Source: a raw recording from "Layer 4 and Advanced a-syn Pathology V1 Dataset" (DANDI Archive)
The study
Alpha-synuclein preformed fibrils, which seed Lewy-like aggregates, were injected into mouse primary visual cortex (V1), and neuronal calcium was imaged there in vivo: in Scnn1a-Cre:GCaMP8s mice at 3-6 months after injection, and in Thy1-jRGECO1a mice at a later stage.

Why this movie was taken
It is one of many runs collected to follow layer 4 activity. This live Scnn1a-Cre:GCaMP8s mouse was filmed 5 months after injection; the file does not say whether it got fibrils or was a control. The run is labelled DG, read as drifting gratings; stimulus times are not stored. GCaMP8s, mainly in layer 4 excitatory neurons, brightens when they fire and does not label aggregates. Left: two-photon fluorescence, fixed contrast. Right: same field, rise above each pixel's 30th percentile in this clip, 0% (black) to +58% (white); fine speckle is noise, embossed edges are motion. The clip covers 59.6 s of a longer run: 150 frames, each averaging 4 raw frames taken at 10 Hz (0.4 s per frame), so fast events are blurred. Frames were rigidly aligned and smoothed; bleaching is uncorrected. Scale not recorded; orientation may be rotated or mirrored.

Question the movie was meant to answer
Which cells in this field change in fluorescence during the visual stimulation run, when, and are any changes shared between cells?

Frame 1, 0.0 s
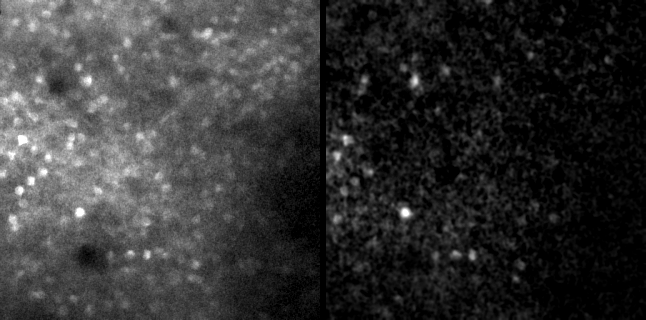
This field is a sheet of excitatory neurons, mainly in layer 4 of the visual cortex of a live mouse, whose small, closely packed cell bodies glow with GCaMP8s over a haze of labelled dendrites and axons. The round dark gaps are probably blood vessels, which carry no sensor. Layer 4 cells receive visual input from the thalamus and from one another. When they spike, calcium enters through voltage-gated channels, binds the sensor and brightens it, then is pumped out. In mouse V1, cells preferring different orientations are intermixed, so a grating should recruit a scattered subset, while locomotion or arousal can shift many cells together. The run asks which cells fire and whether they do so together, in cortex that may or may not carry synuclein pathology.

At the start, activity is already sparse and uneven. One neuron near a vessel is far above its own baseline, so it has probably just fired a burst, and a few scattered cells, including a neighbouring pair beside that vessel and a loose group in the brightest tissue, are moderately raised. Most visible somata are near baseline; a steadily bright soma may simply hold more sensor. Without stimulus times, this could be visual or spontaneous firing. The dim flank probably reflects weaker labelling or optical access, so silence there is uncertain.

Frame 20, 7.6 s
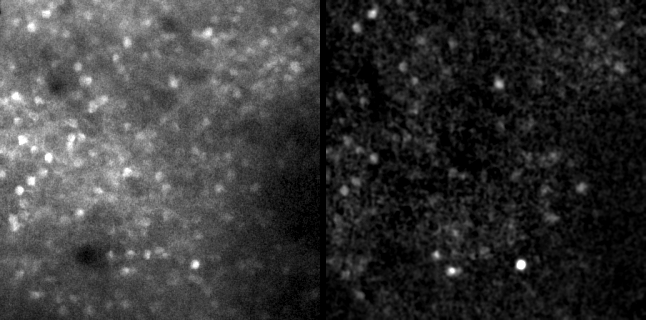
The active set of neurons turns over within seconds: calcium rises cell by cell, each on its own schedule. The neuron near the vessel that was bright at the start dims to roughly half by 1.2 s, flares again from 3.6 to 4.4 s and is quiet by 6.4 s, as expected of separate bursts with calcium cleared between them. A cell at the field's edge, beside the brightest tissue, jumps up at 2.0 s, stays high to 4.4 s and drops sharply at 4.8 s. By contrast, a neuron farther from that vessel is already climbing at 0.4 s, reaches the top of the display by 2.0 s and stays high, so it is probably firing repeatedly. By 7.6 s other cells have joined, including two far from the vessel and a faint one at the border of the dim flank, so that region is not wholly silent.

The haze collapses together at 0.8 s, returns by 2.4 s and collapses again at 4.8 s. Shared neuropil input could do this, but so could axial motion, so I would not call it population synchrony.

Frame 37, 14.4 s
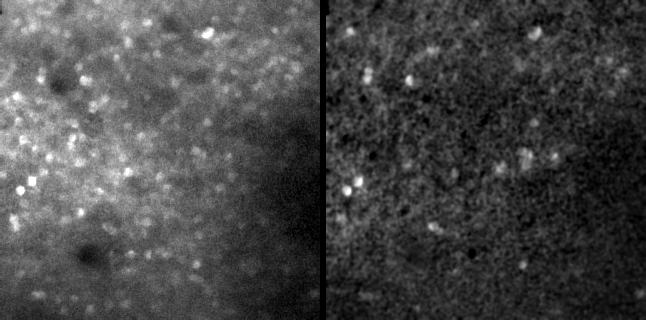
Activity passes to a different small set of neurons, again with each cell on its own schedule. The brightest neuron at 7.6 s stays high through 10.8 s, then fades unevenly to near baseline by 13.6 s, as expected if its firing winds down and pumps clear the calcium. In the most strongly labelled tissue, two adjacent neurons fire in turn: one climbs from 10.4 s to the top of the display at 10.8 s, and its neighbour jumps from near baseline to the top at 11.2 s, just as the first begins to fade. The second is still raised at 14.4 s, and because GCaMP8s itself decays faster than that, it probably kept firing. The first is bright again at 14.4 s, so the pair is not simply one cell's light spilling over. A third cell nearby is bright only from 12.8 to 13.6 s.

The neuron just above the larger vessel, bright at the start, fires another short burst from 12.0 to 12.8 s. The haze is raised at 10.8 to 11.2, 12.8 and 14.4 s without most somata joining, which argues against widespread firing. Cells brightening beside the smaller vessel at 14.4 s rise beyond the haze around them, so they are probably active.

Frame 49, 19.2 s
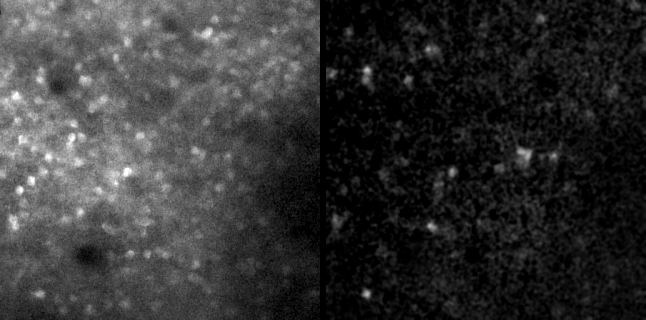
Calcium keeps moving between small sets of neurons, with some transients lasting seconds and others about a second. Of the pair lit in the brightest tissue, one cell fades from 14.8 to 16.0 s while its neighbour stays high until 17.2 s before fading, so their firing probably ended separately. A neuron deeper in the labelled tissue climbs gradually from 16.4 to 18.4 s, and one beyond the larger vessel rises from 16.4 s and is still raised at 19.2 s. At 16.4 s the neuron just above that vessel flares to the top of the display for less than a second, and a cell in the row beside the vessel jumps in the same sample; a second row cell peaks at 16.8 s, and the row cells have mostly faded by 17.6 s. Several separated cells starting within 0.4 s suggests shared input, although one coincidence, with the haze also up, is weak evidence.

The neurons beside the smaller vessel stay raised through frames with low haze and brighten unequally, making real calcium signals more likely. By 19.2 s haze and several cells fall together; reduced shared input could contribute.

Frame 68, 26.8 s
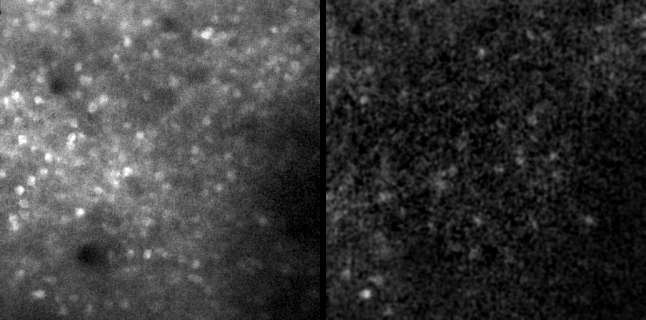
The neurons keep passing activity around in small sets, and one vessel-side cell keeps repeating. The neuron just above the larger vessel flares at 20.0 to 20.4 s, is near baseline at 21.6 s, climbs again from 23.2 s to a stronger peak at 24.0 s and drops by 24.8 s. With its earlier bursts near 0, 4, 12.4 and 16.4 s, these fall close to multiples of 4 s, as repeated responses to a regular stimulus would. Beside the smaller vessel, one of the previously raised cells peaks at 20.0 s, drops by 20.8 s and then stays moderately raised, so it keeps firing more weakly. Two neurons far apart flash together at 21.6 s and are largely down by 23.2 s; one shared sample does not establish common input. A neuron deeper in the labelled tissue stays raised from 22.4 to 24.4 s, suggesting longer firing.

A neuron inside the dim flank stands out at 23.2 and 24.4 s and again at 26.8 s, strengthening the case that weak signal there is not silence.

A cell near the lower edge peaks at 23.6 s and stays above the surrounding haze through its rises and falls, so it probably does fire. At 26.8 s haze is broadly up with few distinct somata, arguing against widespread firing.

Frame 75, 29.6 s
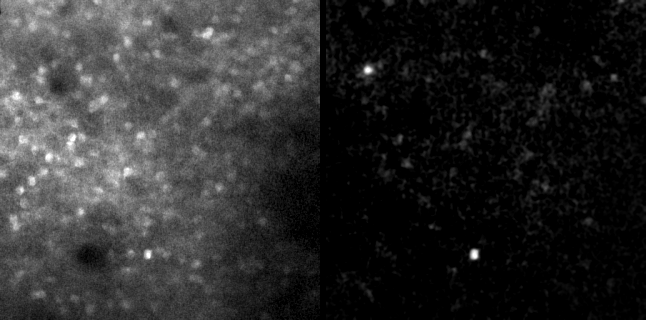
Two neurons now carry sustained calcium signals while the rest of the field quiets. One in the row beside the larger vessel jumps from near baseline at 27.2 s to a strong peak at 27.6 s and is still bright at 29.6 s. A neuron next to the smaller vessel is weakly raised at 27.6 and 28.0 s, far brighter by 28.8 s and persists too. Both stay bright as the haze collapses, so focus shifts alone cannot explain them; each is probably still firing, with a separate onset.

Several scattered cells are raised together at 28.8 s, in the bright tissue, near the larger vessel and farther away, and most fade within 0.4 to 0.8 s. They may share a brief input, perhaps visual, but the haze falls then too, so motion could add to that drop. The bright cell near the lower edge fades by 28.8 s while the haze is still up, favouring its own calcium decay over focus drift alone.

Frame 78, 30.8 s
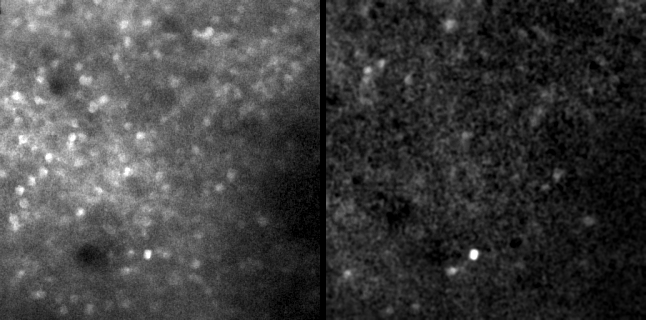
The two neurons that were firing together now part ways, so their activity probably ends independently. The cell in the row beside the larger vessel stays at the top of the display range from 29.6 to 30.8 s, more than 3 s after its onset. That is longer than a single GCaMP8s transient usually lasts, so it is probably still spiking, though clipping hides any change in rate. The neuron next to the smaller vessel fades in steps even as the haze rises at 30.8 s, as expected when firing wanes and calcium is pumped out.

A neuron just below the sustained cell is barely raised at 30.0 s, clearer at 30.4 s and brighter at 30.8 s, suggesting a new, more gradual calcium rise. A cell near the lower edge and one far beyond the smaller vessel begin similarly at 30.4 s.

The haze is lowest at 30.0 s and broadly up at 30.8 s. Motion or shared neuropil input could explain this, so cells first appearing at 30.8 s, including the fading neuron's neighbour, remain uncertain.

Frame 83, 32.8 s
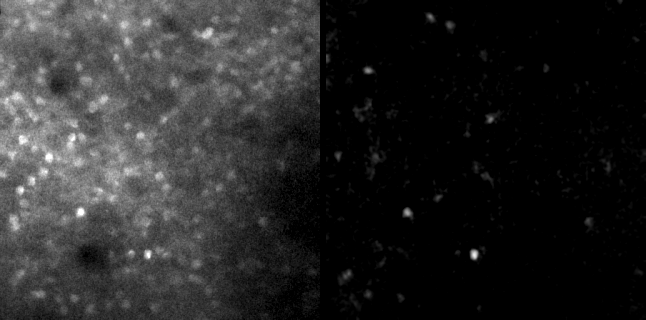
Another vessel-side neuron fires again while the long-active one continues. The cell in the row beside the larger vessel stays strongly raised through 32.8 s, over 5 s after its onset, so repeated spiking remains the best explanation. The neuron just below it, which seemed to be starting a gradual rise, instead fades from 31.2 s and is nearly gone by 32.8 s: a short transient that its bright neighbour did not share.

Just above that vessel, a neuron rises from near baseline at 32.0 s, peaks at 32.4 s and is still raised at 32.8 s. It is the cell that flared at 20.4 and 24.0 s and near 0, 4, 12.4 and 16.4 s, so this is at least its seventh burst, again close to a multiple of 4 s. Two cells in and beside the brightest tissue jump with it. A dim-flank neuron peaks at 31.6 s and then fades.

Of the pair beside the smaller vessel, one fades while the other stays raised, making real calcium more likely in the latter. Haze collapses within 0.4 s at 32.8 s. Its deep drops near 1, 5, 21, 25, 29 to 30 and 33 s keep a similar beat of about 4 s, which a regular stimulus acting on shared neuropil input explains more readily than motion does.

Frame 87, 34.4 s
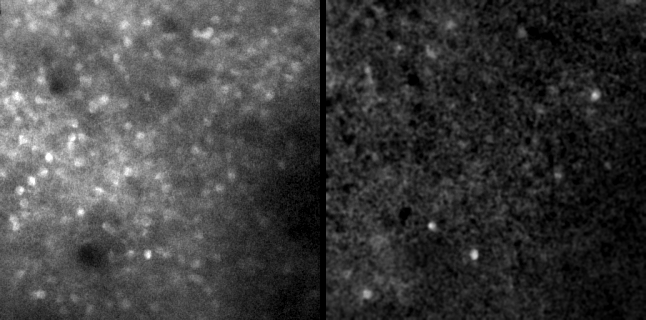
The long-active neuron beside the larger vessel is probably starting to slow its firing. It rebounds to the top of the display at 33.2 s, over 5 s after onset, then dims steadily to 34.4 s even as the haze rises, although it remains far above baseline.

The neuron just above that vessel ends its latest burst quickly, dropping sharply at 33.2 s and nearly gone by 33.6 s. In the brightest tissue, another neuron rises at 33.2 s, stands out at 33.6 s while the haze is at its lowest, and fades by 34.4 s: a brief transient on its own schedule.

From 34.0 s the haze climbs across the field while the cell above the vessel stays below its own usual baseline. A neuron that bursts often has a raised baseline, so this probably means it is silent, not displaced, and sideways tissue drift is only a few percent of a cell diameter. The haze rise is therefore more likely shared neuropil input than sideways motion, although a focus change is not excluded. The signal at the larger vessel's border strengthens over two samples; it lies where a cell flared at 28.8 s, so renewed firing is likely. The distant cell and the lower-edge cell that brighten at 34.4 s remain uncertain.

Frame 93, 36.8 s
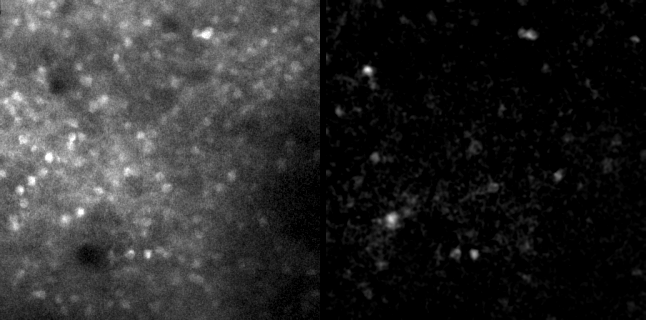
Calcium activity passes to neurons beside both vessels. The long-active cell in the row beside the larger vessel dims but is still clearly raised at 36.8 s, over 9 s after onset, so its firing is probably waning rather than over; its row neighbour also stands out then.

Just above that vessel, the repeatedly active neuron rises at 36.0 s and peaks at 36.4 s, about 4 s after its last burst, then drops while its immediate neighbour, quiet until now, jumps at 36.4 s and stays bright. The two therefore have separate signals. Beside the smaller vessel, a neuron that has stayed moderately raised jumps further at 36.0 s and stays bright; a dim-flank border cell peaks at 36.0 s and fades. Several cells thus rise within 0.4 s of 36 s, which favours a shared input.

The haze collapses at 36.8 s, yet these vessel-side cells persist, favouring real calcium. Of the cells I doubted, the one at the larger vessel's border fades after 34.4 s, and the distant one declines over about 2 s, as calcium clearance would. A bright pair beyond the smaller vessel rises from 36.4 s and stands out as the haze drops, making firing there likely.

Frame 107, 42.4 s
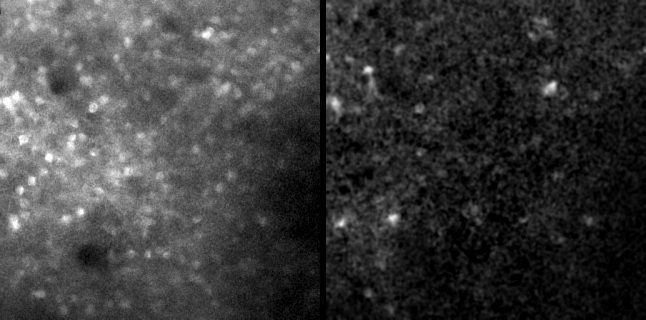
The longest-active neuron finally falls quiet. The cell in the row beside the larger vessel is only weakly raised at 37.6 s and near baseline by 38.8 s, about 11 s after onset. That gradual decline fits firing that tapers off while pumps clear the calcium.

In the brightest tissue, a neuron jumps to the top of the display at 37.2 s, then fades over about 3 s. The haze is then near its lowest, so this is probably a real burst. A neuron deeper in the labelled tissue is raised from 38.0 to 39.2 s.

Just above the larger vessel, the neighbour of the repeatedly active neuron stays raised throughout, dimming by 39.2 s and recovering by 40.4 s; the repeater itself flares at 40.0 and 40.4 s, about 4 s after its last burst, as do a cell at that vessel's border and one far beyond the smaller vessel. Beside the smaller vessel, a neuron dims to 40.8 s, then peaks at 41.6 s, suggesting renewed firing. The far cell's neighbour has been raised since 38.0 s and also peaks at 41.6 s. They overlap but started 2 s apart, so the changing outline there reflects two cells with different time courses.

Haze is broadly up at 42.4 s, so new edge cells remain uncertain.

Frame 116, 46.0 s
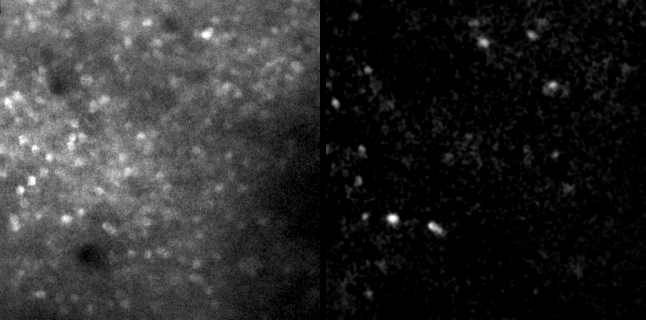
Three separated sites now rise almost together. Just above the larger vessel, the repeater's neighbour, active since 36.4 s, fades from 42.4 to 44.0 s, then jumps to the top of the display at 44.4 s and stays there through 45.6 s, so it has probably fired a fresh, stronger burst. At 44.8 s, an elongated signal also appears beside that vessel's upper border, probably two touching somata, and a neuron far beyond the smaller vessel rises from 44.4 s.

All three stay raised as the haze collapses at 46.0 s, which favours real calcium, although the distant cell is already fading. The start falls about 4 s after the shared onset near 40 s, which strengthens the case for a common, regularly timed input. The repeater itself rises only weakly at 44.8 s, then drops below its usual baseline from 45.2 s, so nearby cells did not all join.

A neuron beside the smaller vessel stays raised through 45.6 s and dims at 46.0 s, just as another cell beyond that vessel rises. The second brightens while the haze falls, so its change is probably its own calcium.

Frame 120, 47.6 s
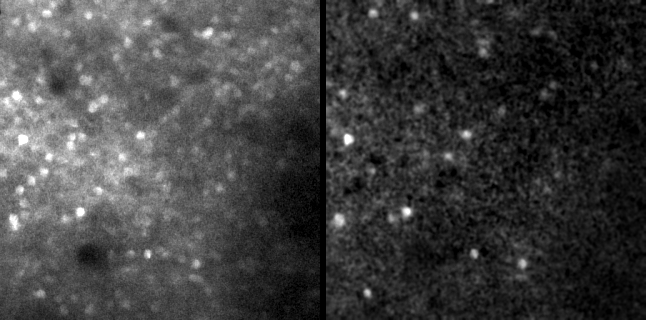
A different group of neurons starts between 46.4 and 46.8 s. Just above the larger vessel, the repeatedly active cell, below its usual baseline since 45.2 s, jumps high and stays there, while its immediate neighbour continues a fade that began at 46.0 s. In the brightest tissue, one soma goes from near baseline to the top of the display in the same sample, and a cell at the field's edge rises with it. The neighbour's fade started before these jumps, and few other somata change in either direction, so new firing in a small set explains this better than a focus shift, which should alter many cells at once. The repeater returns to the same brightness as in its earlier bursts, so it is probably the same cell in the same focus.

Other changes are more gradual. A neuron in the row beside the larger vessel, the outermost cell beyond it and two deeper in the labelled tissue build up from 46.8 to 47.6 s, though the haze climbs too. The elongated pair fades steadily against that rising haze, as expected when firing ends and calcium is cleared.

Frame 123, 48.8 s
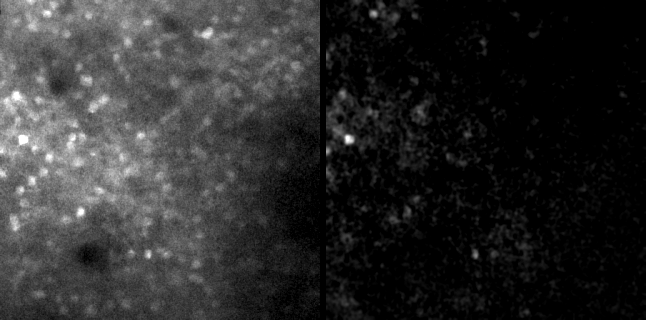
Most neurons in the latest round stop firing one after another, while one stays strongly active. In the brightest tissue, the soma that jumped at 46.8 s remains near the top of the display through 48.8 s, whether the haze is low, high or collapsed, so it is probably still spiking.

The two neurons deeper in the labelled tissue fade after 47.6 s. The outermost bright cell beyond the larger vessel dims at 48.4 s relative to the rising haze and is gone at 48.8 s, so falling calcium is the better explanation for all three. The lower-edge neuron, bright at 47.2 s, also fades steadily and is quiet by 48.8 s. The neuron in the row beside the larger vessel is still strong at 48.4 s, so these cells did not stop together.

At 48.8 s that row neuron and the repeater just above the vessel dim abruptly as haze collapses. The row neuron stays clearly above the haze around it, so part of its drop is lost neuropil glow and it has not fallen silent.

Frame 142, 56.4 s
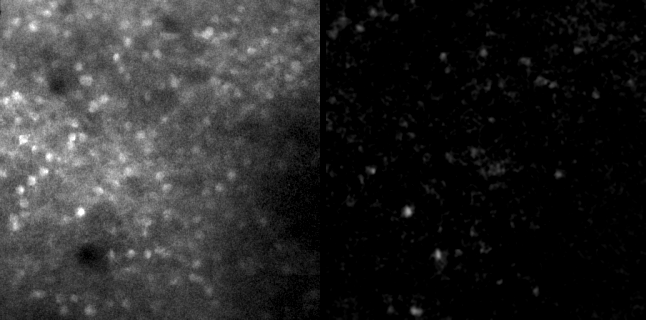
The brightest-tissue neuron that was still strong at 48.8 s dims to a weak signal by 50.0 s, probably because its firing wound down. Another cell there peaks at 50.0 s and is gone by 52.8 s. Firing then appears most clearly far beyond the smaller vessel: one soma is strongly raised and two close neighbours are moderately raised at 52.8 s. All three stand out while the haze is nearly absent, which favours real calcium, and they end at different times, with one of the two neighbours still high at 55.2 s. They start within about a second of each other near 52 s, so shared input is possible.

A second neuron near the lower edge, quiet until now and distinct from the one that was bright at 47.2 s, rises at 52.4 s, peaks at 54.4 s and is weaker but still raised at 56.4 s. It brightens while the haze is nearly absent, so it is clearly firing; the earlier lower-edge cell stays silent.

The repeater above the larger vessel rises moderately from 51.2 to 52.4 s, falls silent, then brightens again from 56.0 s, about 4 s later, along with a cell at that vessel's border. The haze is low then, so both are probably firing.

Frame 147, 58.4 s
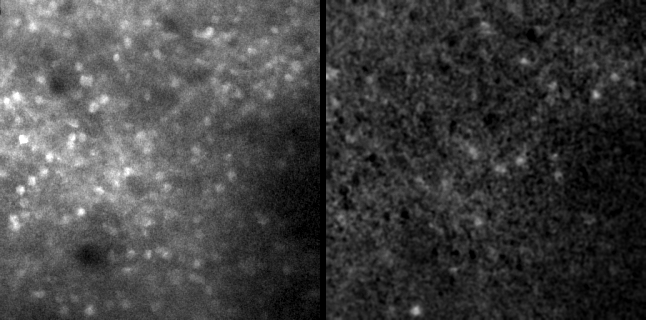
The repeatedly active neuron just above the larger vessel completes a short burst: its calcium climbs to a peak at 56.8 s, when the haze is nearly absent, falls at 57.2 s and is near baseline by 57.6 s while the haze rises. That opposite course favours real firing followed by clearance. The cell at the vessel's border fades alongside it.

Other neurons are starting. One deeper in the labelled tissue appears at 57.6 s and stays raised, and a neighbour joins at 58.4 s, though the second onset coincides with the haze surge. The newer lower-edge neuron weakens at 56.8 s, when haze is lowest, then recovers and holds through 58.4 s; it rises well beyond the haze around it, so renewed firing is likely.

The haze climbs from 56.8 s and most steeply at 58.4 s, while several somata in the brightest tissue look darker than their surroundings. Almost no cell body changes with that last step once the shared glow is set aside, so the dark somata are mostly quiet cells standing out against brighter neuropil. Shared neuropil input explains this better than widespread firing, and a focus change is not needed.

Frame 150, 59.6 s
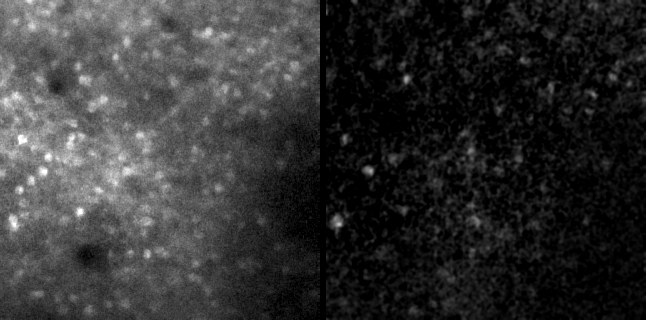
The active set turns over once more as the clip ends. The newer lower-edge neuron loses its calcium signal in steps after 58.4 s and is only weakly raised by 59.6 s, so its firing has probably stopped. An elongated signal at the larger vessel's upper border, probably the earlier pair, flashes at 58.8 s and is nearly gone by 59.6 s, which suggests a brief burst.

Beside the smaller vessel, a neuron rises at 59.2 s and stays bright at 59.6 s as the haze falls, and one at the field's edge beside the brightest tissue does the same. Both are probably starting to fire. Another soma in the brightest tissue appears in one sample, so it is less certain.

Over the minute, the neurons mostly fired in small, changing sets, some repeatedly. The haze rose and fell on a 4.0 s cycle, about four in ten measured somata shared that rhythm more strongly than any other at this time scale, and the repeater's bursts fell close to multiples of 4 s. That regularity suggests a stimulus schedule, although without recorded stimulus times no grating can be named. In other V1 recordings, neuropil follows drifting gratings more reliably than somata do (PMC5519560). Nothing here identifies synuclein pathology.

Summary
Layer 4 excitatory neurons turn thalamic and local input into spikes. Each burst lets calcium in and brightens GCaMP8s, and the signal fades as pumps clear the calcium. Over this minute, neurons fired mostly in small, changing sets while most visible somata stayed near baseline. At 0.0 s one cell just above the larger vessel was strongly raised; it flared again and again, mostly close to multiples of 4 s, until 56.8 s. Its neighbour was quiet until 36.4 s, then stayed active for about 10 s. One row neuron rose at 27.6 s and stayed raised until about 38 s, probably by repeated spiking; it was raised again at 47.6 s. A cell beside the smaller vessel stayed raised, with waxing peaks, from about 14 to 46 s. Separated groups started near 16.4, 32, 36, 44.4 and 46.8 s, and later signals appeared far beyond the smaller vessel at 52.8 s. The haze rose and collapsed throughout on a 4.0 s cycle.

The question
The movie answers much of this. It shows well which cells change and when: the neuron above the larger vessel (near 0, 4, 12.4, 16.4, 20.4, 24, 32.4, 36.4, 40, 47.2 and 56.8 s), the long-active row neuron (27.6 to about 38 s), two separate lower-edge neurons (one on and off from 16.4 to 48 s, the other from 52.4 s) and brightest-tissue neurons (11.2 to 18, 37.2 and 46.8 to 48.8 s). Some changes are shared. The haze follows a 4.0 s cycle, and about four in ten of the measured somata have 4 s as their strongest rhythm between about 1.6 and 7 s, though which cells respond differs from cycle to cycle and they usually end separately. Four other runs of this type, five runs from three mice in all, show a 4.0 s peak too (weaker in one), with haze lowest 1.6 to 2.5 s into each 4 s period counted from the start of the run. A stimulus schedule is the likely cause. Without stimulus times no change can be tied to a particular grating, and fibril effects cannot be judged.

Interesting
1. The row neuron stayed raised for about 11 s, much longer than an isolated GCaMP8s transient and across more than two 4 s cycles. It could reflect arousal, raised excitability or a preferred stimulus shown repeatedly. I am fairly confident of sustained activity, not of its cause. Test: spike inference on the 10 Hz data with stimulus and running records, then compare fibril and control mice.

2. The soma above the larger vessel fires close to multiples of 4 s, but skips some cycles and falls below its usual baseline between bursts, for example at 18.4, 34.4 and 45.6 s. Its neighbour keeps a quite different course. Tuning to some gratings and not others, or local inhibition, could explain the skipped cycles; confidence in the rhythm is high and in its cause moderate. Test: align its bursts to grating orientation.

3. The haze cycle is probably shared, stimulus-driven neuropil activity: in other V1 recordings neuropil responds to drifting gratings more reliably than somata do (PMC5519560). It does not follow sideways drift, and it scales with local brightness, unlike constant stray light. Axial motion or an instrument change locked to the run is not excluded. Test: repeat with the screen off and with a calcium-insensitive marker.

